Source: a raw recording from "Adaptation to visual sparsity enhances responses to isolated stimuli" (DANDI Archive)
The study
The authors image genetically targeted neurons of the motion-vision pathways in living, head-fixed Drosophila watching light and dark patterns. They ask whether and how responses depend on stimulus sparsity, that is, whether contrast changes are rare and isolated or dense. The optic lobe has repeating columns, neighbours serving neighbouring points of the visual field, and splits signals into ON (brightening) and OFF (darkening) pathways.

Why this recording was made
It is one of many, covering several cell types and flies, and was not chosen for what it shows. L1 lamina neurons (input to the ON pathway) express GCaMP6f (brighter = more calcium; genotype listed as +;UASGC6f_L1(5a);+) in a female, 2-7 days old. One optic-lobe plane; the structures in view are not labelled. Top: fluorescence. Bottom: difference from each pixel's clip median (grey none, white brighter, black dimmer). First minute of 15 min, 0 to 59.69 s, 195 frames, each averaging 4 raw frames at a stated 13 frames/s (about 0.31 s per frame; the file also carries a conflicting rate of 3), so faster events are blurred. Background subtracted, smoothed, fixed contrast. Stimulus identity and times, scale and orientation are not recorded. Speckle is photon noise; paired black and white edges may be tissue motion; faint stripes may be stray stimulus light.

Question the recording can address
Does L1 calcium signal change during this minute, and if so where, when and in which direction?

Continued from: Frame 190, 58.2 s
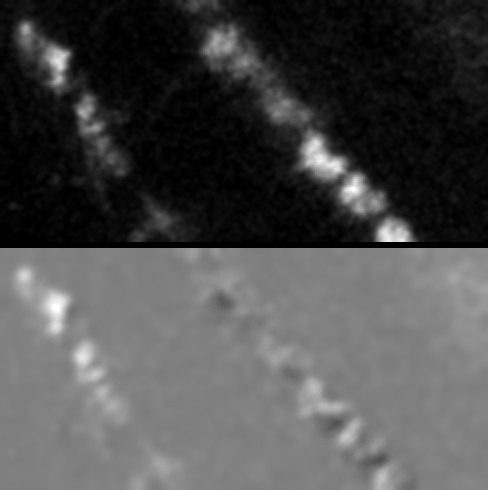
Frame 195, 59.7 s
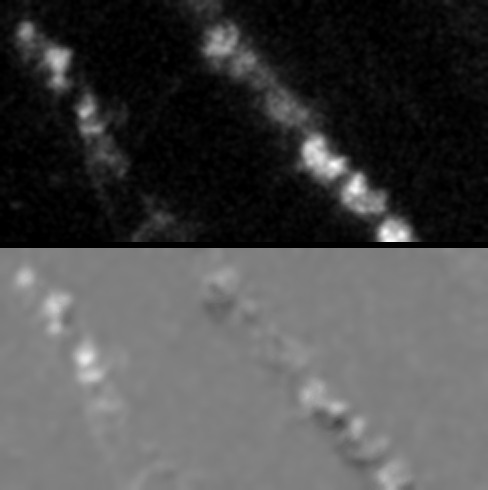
L1 calcium in the dimmer row stays raised to the end of the minute, while the scene remains dark. Stray stimulus light keeps its low level from 58.2 s. Most terminals relax only partly from their first response: the upper ones lose roughly a third to a half and then level off about 20% above their clip medians, the lower one settles near 35%, and a middle terminal stays about 45 to 50% above throughout. Only the branched lowest patch returns to its median. A transient response to dimming followed by a sustained component would fit, as L1 shows in other work (PMC8967382), and the balance of the two appears to differ between columns.

The brighter row still does not follow: its lower terminals stay within a few per cent of their medians, mainly keeping paired edges, and its uppermost one remains slightly dark. Its columns may look outside the stimulated part of space, or its arbors may carry smaller calcium changes.

The brain holds nearly still here. Overall, the dimmer row's main rises and falls follow the light, while the brighter row's larger changes follow the brain's movement.

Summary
L1 neurons relay photoreceptor output to the medulla, one cell per column. From other work, light hyperpolarizes them and dimming depolarizes them, raising terminal calcium; their glutamate, with GABA acting in parallel, makes targets such as Mi1 ON-selective (PMC6845231). The two rows here are probably their M1 and M5 arbors.

Although stimulus times are not recorded, stray stimulus light leaves its mark in the photon noise of unlabelled tissue and gives the timing of wide-field changes. After about 4 s at a low light level, seven flashes follow, each about 1 s on and 1 s off (4.0 to 17.2 s), then darkness to 21.2 s, steady intermediate light to 57.8 s, and darkness again. Dimmer-row calcium falls at each light onset and rises at each offset, stays raised in the dark from 17.5 to 20.9 s, drops to a low level in steady light, and rises again at 58.2 s. Under steady light, brief rises run along the row near 27, 40, 47 and 56.5 s. The brighter row barely responds; its larger changes follow brain movement.

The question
Yes. L1 calcium changes in both directions, mainly in the dimmer row, with the OFF sign expected of L1. Between light and dark phases the swing is about 80% of the median in the lowest patch, 45% in one middle terminal and 15 to 30% elsewhere, but about 5% or less in the brighter row. The changes remain after position is followed and do not correlate with it over the flashes. A second L1 fly, recorded from its start, shows the same sequence at the same times, and a third, recorded later, matches the overlapping part. What remains uncertain is the small or slow signal: the brighter row's hump at 0 to 9 s and its changes at 23.7, 26.8, 44 and 49 s fit tilt, slip or depth change, and the dimmer row's slow decline to about 38 s could include bleaching or drift.

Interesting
1. The brief rises pass from terminal to terminal, from the uppermost terminal toward the lowest patch at 26.8 to 27.1 s and 56.3 to 56.9 s, and the other way at 40.0 to 40.3 s and 46.8 to 47.4 s, often ending in an undershoot. Narrow dark features crossing the visual field in opposite directions would do this. Confidence is fairly high, since a second fly shows the same order in the last three; the stimulus shape is inferred. The stimulus record would settle it.

2. The brighter row is nearly silent. In the second fly its upper terminals respond by about 20 to 30% and its lower ones not at all, so column position relative to the screen may matter; in the third, neither end clearly responds, so a difference between arbors is also possible. Confidence in the cause is low. Tracing single L1 cells through both layers while mapping receptive fields would separate these.

3. Diffuse signal beyond the brighter row flares at several light onsets and around each passing rise, in two flies, and often increases when L1 calcium falls. It is probably other labelled tissue with a different response sign, but its identity is unknown. A wider field and the driver's expression pattern would help.

